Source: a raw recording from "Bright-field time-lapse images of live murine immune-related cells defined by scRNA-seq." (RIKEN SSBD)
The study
The depositors filmed single live mouse cells in bright field, then isolated each with an automated cell picker and profiled it by single-cell RNA sequencing, which gave its type. One set covers three cell lines; the other covers primary peripheral blood mononuclear cells (CD4+ T, CD8+ T and B cells).

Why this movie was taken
It is one of many single-cell recordings in the blood set, made to pair live images with a sequencing-defined type; it was not chosen for any event. It shows one primary CD4+ T cell. No treatment, stimulus or control is recorded; medium, temperature and substrate are unknown. Greyscale transmitted light, one focal plane, 20x objective; there is no fluorescent marker, and brightness is optical contrast that depends on focus. 30 frames, 1 min apart, 0 to 29 min. The single panel is a 32 x 32 µm crop, enlarged 4x from 0.32 µm pixels (0.08 µm per pixel as shown), so fine detail is interpolated. The crop appears to be re-centred on the cell in each frame (inferred), so travel across the dish cannot be read. Contrast is fixed; no frames were dropped or averaged.

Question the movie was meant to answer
What do the outline, size and internal texture of this cell look like over 29 minutes, and do they change?

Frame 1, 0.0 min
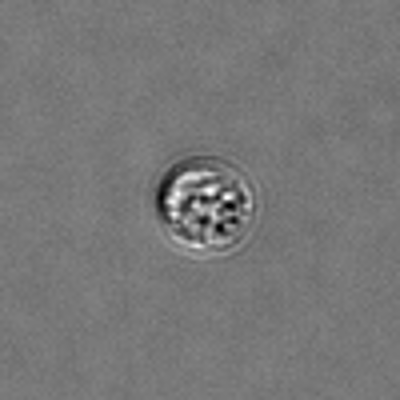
This is a single primary mouse CD4+ T cell, a helper lymphocyte whose identity comes from sequencing rather than from anything visible here. In blood such cells are typically small and quiescent: a nucleus packed with condensed chromatin fills most of the volume, surrounded by a thin cytoplasm holding a few mitochondria and an actin cortex under a microvillus-covered membrane. Cortical tension keeps the resting cell round. Chemokine or adhesion signals can polarise it into an actin-rich leading edge and a trailing uropod within minutes, whereas antigen-driven growth takes many hours. With no recorded stimulus, the movie asks whether outline, size and texture hold steady over 29 minutes.

At the start the cell is rounded and unpolarised, with a smooth, nearly circular, continuous edge and no lamellipod, uropod or bleb. It measures roughly 8 µm across, fitting a small resting lymphocyte rather than an enlarged blast, though size alone cannot prove quiescence. Coarse dark and bright patches fill most of the interior, probably clumped chromatin with overlying organelles, which unlabelled bright field cannot separate. The dark crescent along one side may be cytoplasm beside an off-centre nucleus, or simply refraction at the curved edge. The intact outline gives no sign of lysis, but one frame cannot establish viability.

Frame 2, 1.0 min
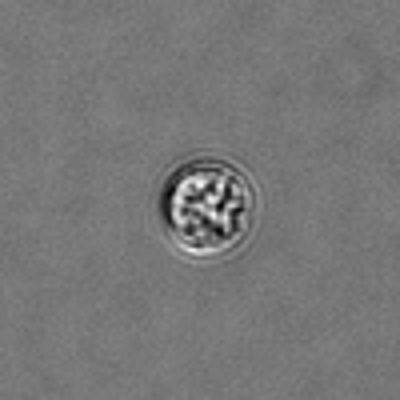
The T cell keeps its rounded, unpolarised form over this minute, at about 8 µm across with no protrusion, so its cortex is still holding an even shape. The interior pattern, however, is largely replaced: separate dark spots give way to branching, connected dark patches that I cannot match one to one.

Interphase chromatin domains generally shift only a fraction of a micrometre in a minute, so a wholesale remodelling of the nucleus is unlikely. A loosely attached, round cell probably rolled or tilted, bringing different chromatin and organelles into the focal plane, and mitochondria or vesicles moving in the thin cytoplasm could add to this. A small focus change could do the same, and the sharper rings around the cell fit that.

The dark crescent stays on the same side while the texture changes, which favours edge refraction over my earlier alternative of cytoplasm beside an off-centre nucleus, though it does not exclude it.

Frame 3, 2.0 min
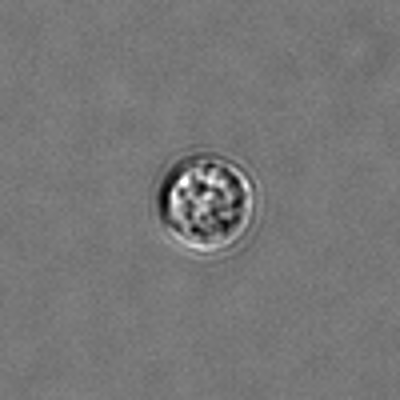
The T cell is still round and unpolarised, about 8 µm across, so its cortex shows no sign of the actin-driven protrusion that would start migration or spreading. The interior pattern has turned over again: the branching dark patches are now smaller, mostly separate spots, with the heaviest ones lying just inside the margin opposite the dark crescent. I cannot trace individual patches across the minute, so no direction of rotation or organelle transport can be read.

Two turnovers in two minutes, with outline and size steady, make nuclear remodelling still less likely. Rolling of a loosely held cell and organelle movement in the thin cytoplasm both remain possible, but the edge fringes changed too, so a focus shift probably contributes. The crescent stays on the same side. If the cell is rolling, a structure inside it should have moved, so this again favours edge refraction. A faint kink at the crescent's lower end is too small to call a protrusion.

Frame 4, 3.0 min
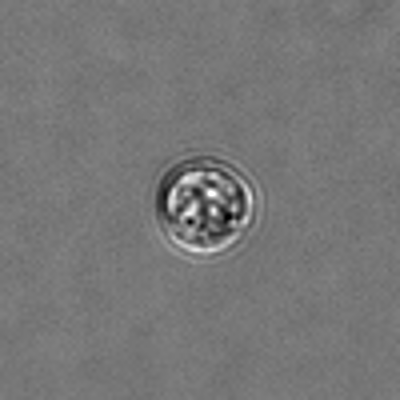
The T cell stays round and unpolarised at about 8 µm across, with no lamellipod, uropod or bleb, so its cortex is still resisting any change of shape. The faint kink at the crescent's lower end has not grown into a protrusion.

Inside, the many small dark spots give way to broader bright and dark patches, with two compact, very dark spots in the lower half. These spots could be vesicles, granules or mitochondria, but they could also be overlapping chromatin, and I cannot trace them back to the previous minute.

The crescent keeps its side but becomes paler and spreads along the upper margin, leaving a smoother band between the outer edge and the textured interior. Because the edge fringes change as well, a shift in focus or cell height probably explains much of this. The band could also be cytoplasm beside an off-centre nucleus, revealed as the cell tilted, so my preference for edge refraction alone should be held more loosely.

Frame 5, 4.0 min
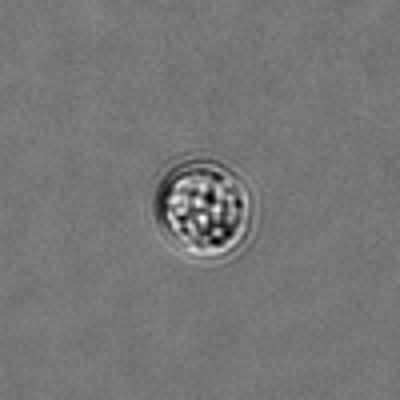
The T cell remains compact and unpolarised at about 8 µm across, but its lower-left margin is now slightly flattened: the bright edge there runs almost straight, while the fainter surrounding fringe still curves around it. With no protrusion or narrowed rear, this is not polarisation. A small, local relaxation or pull of the cortex could flatten the margin, but so could a tilt that turns an uneven part of the cell into profile, and one frame cannot separate them.

Inside, the broad patches break up into many smaller spots, several very dark and lying close to the margin. The two compact spots of the last minute cannot be identified among them, so they provide no track of organelle movement. Organelles in the thin peripheral cytoplasm could give marginal spots, though chromatin beneath the nuclear envelope could too.

The smooth upper band seen a minute ago has narrowed, with dark texture now nearer the edge. Such quick reversal suits a change of tilt or focus better than lasting displacement of the nucleus.

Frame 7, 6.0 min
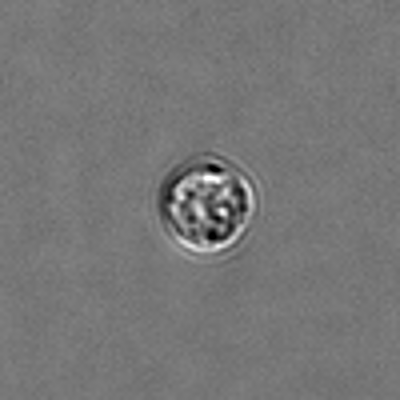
The T cell's lower-left margin has rounded out again, so the flattening at 4 min was short-lived. A minute later the cell looked slightly oval, a little taller than wide, with a straighter side along a heavier crescent; by 6 min it is nearly circular again at about 8 µm, though the upper-right margin now looks a little straight. Cortical tension could be pulling small deformations back to round, but an uneven cell tilting would also present different profiles. Without a growing protrusion or a lasting long axis, this is not polarisation.

Inside, the spots gave way to elongated streaks and then to patches again. A very dark body now lies against the upper margin with a bright band beneath it, and another lies near the lower margin. Either could be an organelle cluster or a surface fold, but I cannot trace them back. The crescent darkened and then paled while staying on the same side, so refraction fixed by the illumination still fits, with strength varying with tilt or focus.

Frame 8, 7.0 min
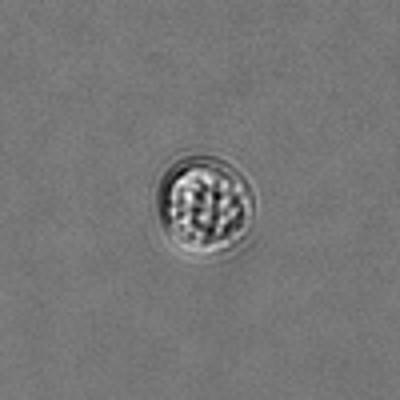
The T cell stays round and unpolarised at about 8 µm across, and the slightly straight upper-right margin of the last minute now curves evenly. With no protrusion, these small outline changes still look like passing fluctuations in cortical shape or changes of tilt, not the start of migration.

The very dark body at the upper margin and its bright partner are gone, and the one near the lower margin is no longer distinct. A surface fold could have flattened, or an organelle cluster could have moved or turned out of the focal plane; one-minute sampling cannot say which.

The textured interior now sits toward the lower part of the cell, leaving a smoother band along the upper and upper-right margin, much as at 3 min. Its return makes an off-centre nucleus with thicker cytoplasm on one side, intermittently turned into view, a little more plausible. However, the crescent has darkened and the bright lower and right edge has weakened, so a focus shift could also produce the band.

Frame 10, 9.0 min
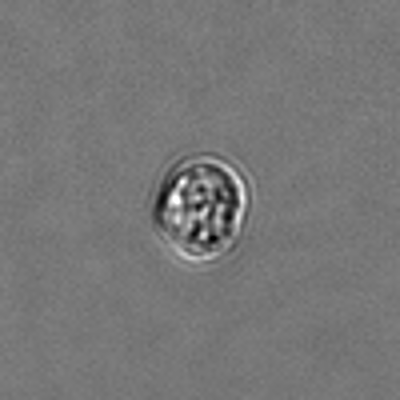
The T cell departs from its round form more than at any earlier point. It is still nearly circular at 8 min, but a minute later it is egg-shaped, about 8.6 µm tall and 7.4 µm wide, with a flat lower-left margin meeting a blunt corner at the crescent's lower end and a slight dent low on the opposite side.

Corner and dent together suggest real cortical deformation, probably from uneven actomyosin tension or a local attachment, although a lopsided cell turning into profile remains possible. The corner lies where the faint kink appeared at 2 min and beside the flattening at 4 min. Such recurrence would be less expected of a freely rolling cell, so I hold rolling more loosely. With no lamellipod or uropod, this could be early polarisation or another passing fluctuation.

A dark ring with a bright centre, perhaps a vesicle or surface fold, appears near the lower-right margin at 8 min. By 9 min, dark spots flank a bright one near the bottom, but I cannot confirm it is the same structure.

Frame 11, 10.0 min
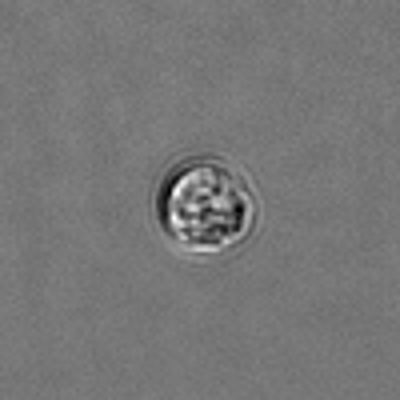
The T cell has lost its egg shape within a minute and is again about as tall as it is wide, near 7.8 µm, so the long axis at 9 min was a passing deformation or a change of profile, and early polarisation now looks unlikely. The blunt corner at the crescent's lower end has rounded off, while the bottom margin has become flat, meeting the lower-right rim at a small notch, and the upper-right margin is also straighter.

The cell thus exchanges one set of flats and corners for another instead of building a front and rear. Uneven actomyosin tension shifting around the cortex could do this, but so could a lumpy cell tilting to show other facets. Losing the corner weakens my argument that it marked a fixed site, so rolling regains some ground.

Dark material now lines the right margin, perhaps organelles or peripheral chromatin, but I cannot trace it back. The crescent is broader on its usual side, so focus or tilt probably changed too.

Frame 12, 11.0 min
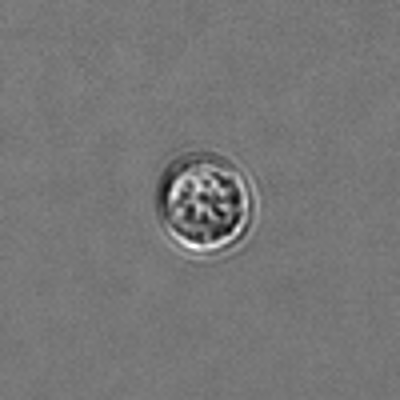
The T cell rounds up again: the flat bottom and the notch at the lower-right rim have gone within a minute, leaving a smooth curve and a width still near 8 µm. Only a slight angle at the upper-right margin remains, so the cortex still forms no front or rear. Cortical tension restoring a round shape fits, as does a tilt that hides the flat facet.

Inside, the irregular patches give way to compact dark spots around a central one, with more along the lower-right margin. Some may be chromatin clumps, since mouse nuclei gather heterochromatin into chromocentres, but organelles could look the same and I cannot trace them back.

The textured interior again sits low, leaving a smooth upper band as at 3 and 7 min. The lower rim is now bright, whereas at 7 min it had weakened, so one focus setting does not explain both. This modestly favours an off-centre nucleus turned into view, though focus or tilt clearly changed too.

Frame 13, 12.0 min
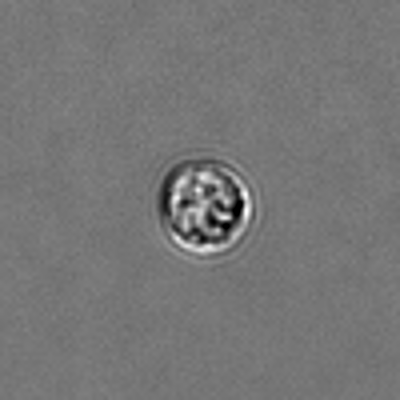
The T cell is evenly round again and still unpolarised. The slight angle at the upper-right margin has smoothed out, so it was another passing deformation or change of profile, with no front or rear forming.

The smooth upper band has shrunk to a thin rim, and the cell looks slightly shorter, near 7.5 µm, which is within the uncertainty of its blurred edge. The lower rim stays bright while the band narrows. A small tilt, turning thicker cytoplasm on one side of an off-centre nucleus out of profile, would fit, as would that cytoplasm drawing in locally.

Dark material along the right and lower-right margin, present since 10 min, is now heavier and partly joined around a bright curved streak. If it is one organelle cluster or chromatin mass, its persistence argues against free rolling and favours rocking in place. However, dark spots also gathered opposite the crescent at 2 min, so the illumination may simply accentuate that side.

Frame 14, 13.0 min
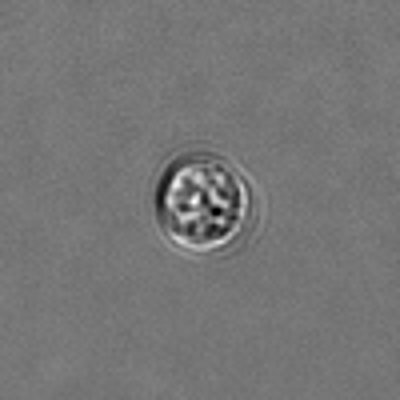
The T cell may be pushing out a thin, low-contrast fringe of cytoplasm on the side opposite the crescent. A faint arc now curves more than 1 µm outside the bright right rim, from a slight angle at the upper right down to the lower right, whereas a minute ago the fringe hugged the rim. A shallow bleb or thin lamella lying out of focus could look like this, but so could uneven diffraction fringes from a tilted cell. It must last or grow before I call it a protrusion. The textured body remains compact and nearly round.

The heavy dark material along the right margin has broken into paler spots, leaving one compact, very dark spot nearer the centre, perhaps an organelle or a chromatin clump. Its dispersal weakens my argument for a persistent mass and rocking in place. The smooth upper band returns while the lower rim stays bright, so repeated tilting of an off-centre nucleus remains plausible, with focus contributing.

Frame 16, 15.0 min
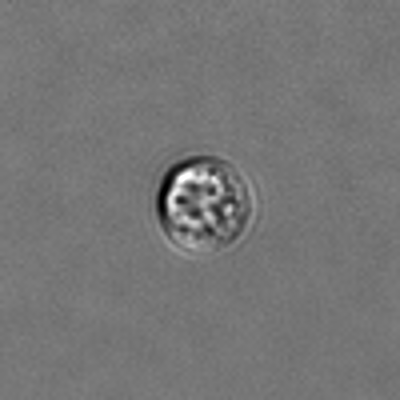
The T cell does not develop the possible fringe of cytoplasm into a lasting protrusion: by 15 min it has a single, nearly circular outline about 8 µm across and is still unpolarised. At 14 min a faint arc still lay outside the right margin, where the bright rim was interrupted beside a dark patch. A minute later the outer edge is closer in and a paler, low-contrast zone separates it from the coarse texture. A shallow bleb drawn back by the cortex, its cytoplasm merging with the body, would fit. However, the crescent has darkened and the bright lower rim has faded, so a change in focus or cell height could also explain this.

The interior went from concentric dark arcs to separate spots, several grouped around a paler centre. These may be chromatin clumps or organelles. The thicker smooth zone now lies on the right, not above, so if it marks cytoplasm beside an off-centre nucleus, the cell has turned.

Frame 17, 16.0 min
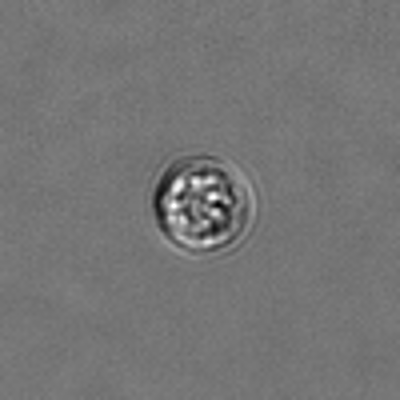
The T cell keeps its overall form, nearly circular, unpolarised and about 7.8 µm across, but now shows a clearer division between a compact textured body and a smooth peripheral zone. The body, roughly 5.5 by 6.5 µm, sits toward the crescent side and bottom. The smooth zone, about 1 µm thick above and 1.5 µm on the right, lies inside the outer edge. An off-centre nucleus full of clumped chromatin, with organelle-poor cytoplasm on its far side, would look like this, and the zone's persistence on the right since 15 min modestly supports that reading. Because it now runs from top to right, my inference at 15 min that the cell had turned is weaker: focus may simply have revealed different parts of it.

The crescent has paled and the bright lower rim has returned, so focus or cell height did change. The upper-right margin is slightly straight again, but nothing protrudes there. Internal spots again cannot be matched to those a minute ago.

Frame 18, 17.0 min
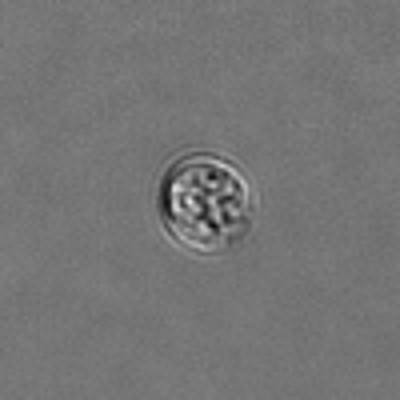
The T cell now shows its clearest candidate for a protrusion so far: a smooth, grey, rounded lobe about 2 µm across at the lower-right margin. The bright rim breaks off on either side of it, with a small notch at its upper end, and coarse texture stops at its base. A bleb, where membrane lifts from the actin cortex and fills with organelle-poor cytoplasm, would look like this. So would a small actin-driven lamella or ruffle. The lobe barely passes the cell's circular outline, so a local indentation or a tilted fold remains possible, and one frame cannot show growth.

Elsewhere the cell is round, about 8 µm across, without a front and rear. The smooth zone on the right has largely gone, with texture now close to the rim there. Its cytoplasm may have shifted into the lobe, or the cell may have tilted, so that zone was less stable than I suggested at 16 min. The lobe lies on the side of the dent at 9 min and faint arc at 13 min, making an active or loosely held patch of cortex more plausible.

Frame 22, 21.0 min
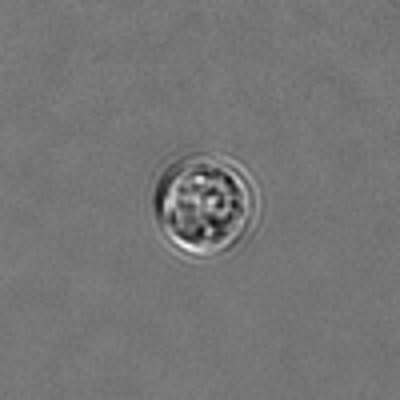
The T cell does not extend the lower-right lobe into a lasting protrusion. By 18 min the rounded lobe has given way to a pale gap in the rim, which has nearly closed by 19 min. At 20 min a smooth grey patch about 2 µm wide, crossed by faint dark streaks, interrupts the rim at nearly the same place. By 21 min the rim there is continuous and the cell is nearly circular, about 8 µm across, though a second, outer rim, brighter than the usual fringe, runs about 1 µm outside it opposite the crescent.

A patch that fades and returns fits a locally active or weak cortex, where small blebs or ruffles form and are withdrawn. In other cells blebs expand over roughly 10 to 30 s and retract over 1 to 2 min [PMC4632591], and in cytotoxic T cells depleted of the actin nucleator subunit Arp3 over about 19 and 32 s [PMC7028084], so one-minute sampling could miss a whole cycle. No growth or retraction was captured, and a lopsided cell rocking back and forth could show the same feature twice.

A very dark spot near the right margin lies in almost the same position at 19 and 20 min. It may be one organelle or chromatin clump, which would argue against free rolling over that minute, but the rest of the texture still turns over. With no lasting front or rear, the cell remains unpolarised.

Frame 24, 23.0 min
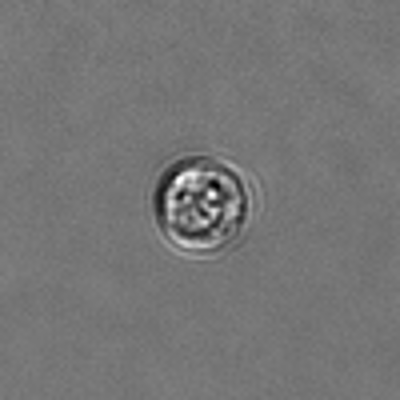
The T cell again shows a possible shallow outgrowth on the side opposite the crescent, but it does not build a lasting protrusion. At 22 min the outer fringe bows to a blunt point more than 1 µm beyond the right rim, and by 23 min a shorter, fainter arc remains around a nearly circular body about 7.5 µm across. This resembles 13 to 14 min, so a small bleb or thin ruffle rising and withdrawing at a locally weak cortex is plausible. Still, a fringe from a tilted cell could look the same.

By 23 min a dark arc separates the lower textured interior from a paler zone about 1 µm thick. It could be the edge of an off-centre nucleus, though the crescent has also spread over the top and a dark rim now follows the right side, so focus or cell height changed too. A dark spot with a bright partner lies near the upper right in both minutes, about 1 µm further inward at 23 min. If it is one vesicle or granule, it moved or the cell tilted, but I cannot confirm its identity.

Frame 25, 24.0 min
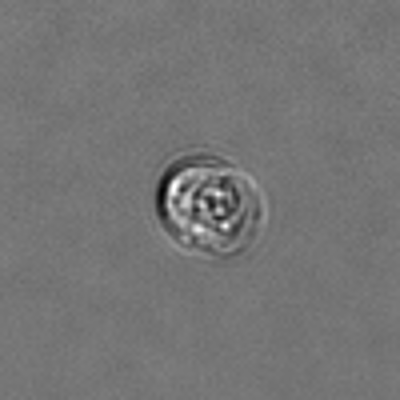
The T cell now shows its strongest evidence of a real outgrowth: a broad, smooth lobe opposite the crescent. It reaches 1 to 1.5 µm beyond the textured body and widens the cell along that axis from about 8.0 to 9.2 µm in a minute, while its height stays near 7.9 µm. It has its own faint rim and meets the body at a notch at the upper right and another at the bottom, which a diffraction fringe alone would not explain.

Its pale, nearly texture-free interior suggests thin, organelle-poor cytoplasm. A wide bleb could form this way, with dark arcs at its base possibly marking the old cortex, but so could an actin-driven lamella. The outer rim lies about as far out as the faint arc at 23 min, so the lobe may already have been there out of focus. That makes the earlier arcs on this side more likely to be real cytoplasm, though tilt of a lopsided cell is not excluded. If the lobe lasts, it could become a front; as yet there is no narrowed rear.

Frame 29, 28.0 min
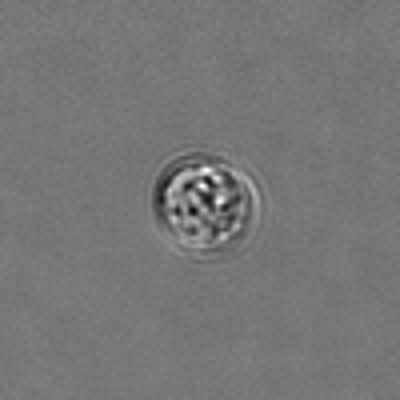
The T cell draws in the broad lobe of 24 min but keeps a shallower outgrowth on the same side, without turning it into a leading front. By 25 min the lower notch has gone, the width has fallen from about 9.2 to 8.7 µm and the outline is nearly circular. From 26 to 28 min a thin cap stays opposite the crescent, reaching up to about 1 µm beyond the textured body and meeting it at a slight angle at the upper right, so that the cell measures about 0.8 µm more along that axis than across it.

Myosin pulling back reassembled cortical actin, or a lamella folding in, could explain the partial withdrawal. The cap has now lasted several minutes, longer than a single bleb in cytotoxic T cells depleted of Arp3, where expansion takes about 19 s and retraction about 32 s [PMC7028084]. Repeated blebbing at one site, a slow thin lamella, or a lopsided cell resting at one tilt would fit better. Through most of the first 12 min this margin carried no such cap although the crescent was just as dark, so an edge fringe set by the illumination alone is less likely, but a change of tilt or focus is not excluded.

The dark spots still cannot be matched from minute to minute. With no narrowed rear, the cell remains unpolarised.

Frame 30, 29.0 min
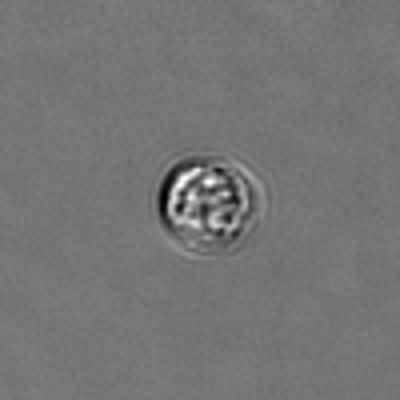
The T cell ends the movie small and unpolarised, but not quite as round as it began: it spans about 8.6 µm along the crescent axis, against 8.3 µm at the start, because the shallow cap opposite the crescent is still there. The cap bows to a blunt angle about 1 to 1.5 µm beyond the bright rim. Having been present in some form since 24 min, it is more plausibly cytoplasm than a passing fringe, though still not a front.

Coarse texture has withdrawn from the bottom, leaving a smooth grey zone roughly 1.5 to 2 µm thick with only faint spots. This could be organelle-poor cytoplasm beside an off-centre nucleus. Earlier smooth zones lay above or to the right, so a real zone at the bottom would mean the cell turned or its cytoplasm shifted. A shallow bleb could also look like this, and the darker crescent and brighter inner rim show that focus or cell height changed.

Over 29 minutes most outline changes were small and reversed within a minute or two; only the cap outlasted that. There was no sustained growth, migration shape or lysis. The texture was renewed almost every minute, probably through tilting or rolling, organelle movement and focus together, which this movie cannot separate.

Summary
A small blood T cell keeps its form through a balance: the actomyosin cortex under its membrane pulls it round, while local weakening of that cortex or actin assembly can push cytoplasm outward. This CD4+ T cell stayed near 8 µm and unpolarised from 0 to 29 min, but its margin was restless. It flattened slightly at 4 min, was oval at 5 min and egg-shaped at 9 min (about 8.6 by 7.4 µm), and was round again by 12 min. Later changes lay mostly on the side opposite the dark crescent: a smooth lobe about 2 µm across at 17 min, a similar patch at 20 min, and a broader lobe at 24 min that widened the cell to about 9.2 µm. That lobe shrank by 25 min but left a shallow cap, up to about 1 µm deep, that was still there at 29 min. Blebs, ruffles or a thin lamella would fit, as would a lopsided cell tilting. The internal texture was renewed within about a minute throughout, probably through rolling or tilting, organelle movement and focus together. No front with a narrowed rear, growth or lysis appeared.

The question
The movie answers this partly. Overall outline and size are answered fairly clearly: the cell is nearly circular and about 8 µm across at 0, 6 and 12 min, departs briefly at 5, 9 and 17 min, and from 24 min carries a shallow cap that makes it slightly longer along the crescent axis, with no net growth beyond the uncertainty of its blurred edge. The texture is coarse and patchy, and it clearly changes: the interior a minute later resembles itself no more than frames at least 4 min apart do (mean correlation 0.33 against 0.32). What changes inside the cell is not answered. Spots could not be followed reliably, and chromatin, organelles, tilt and focus cannot be separated in one unlabelled plane. One untreated cell cannot show whether this appearance is typical of CD4+ T cells.

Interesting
1. Smooth lobes or patches recur on one side (17, 20, 24 min), and a cap then persists there. A locally weak or active cortex could make blebs or a lamella there. Confidence is moderate that some are real cytoplasm, low that the site is fixed: in another CD4+ T cell of the data set, lobes also show opposite its dark crescent, so the lighting may simply reveal them there. In Arp3-depleted cytotoxic T cells a bleb expands in about 19 s and retracts in about 32 s [PMC7028084], so a cap lasting minutes is unlikely to be one bleb. Image membrane and F-actin every few seconds in 3D. Inhibiting myosin should reduce blebs; inhibiting Arp2/3 should remove ruffles, but may itself cause blebbing, since Arp3 loss does so in those cells.

2. The interior is renewed within a minute while the outline stays nearly constant. Thermal motion alone could suffice: by my estimate a free 8 µm sphere in water turns about 30 to 40° per axis each minute, less if it touches the dish, and unresponsive naive T cells are known to drift by Brownian motion [PMC10562802]. Turning within the image plane alone does not restore a match, so the turning would be out of plane, or organelles or focus also contribute. A motionless CD4+ T cell in the data set kept its texture (0.87), so this renewal is not universal, though that cell was seen at a different focus. The change is certain, its cause is not. Label DNA and mitochondria and take fast z-stacks, with fixed cells and anchored cells as controls for focus and rolling.

3. A smooth zone lies above the texture (3, 7, 11 min), to the right (15 to 16 min), then below (29 min). It could be cytoplasm beside an off-centre nucleus in a turning cell. Confidence is low, because focus also changed. Track nucleus, centrosome and membrane together in 3D.

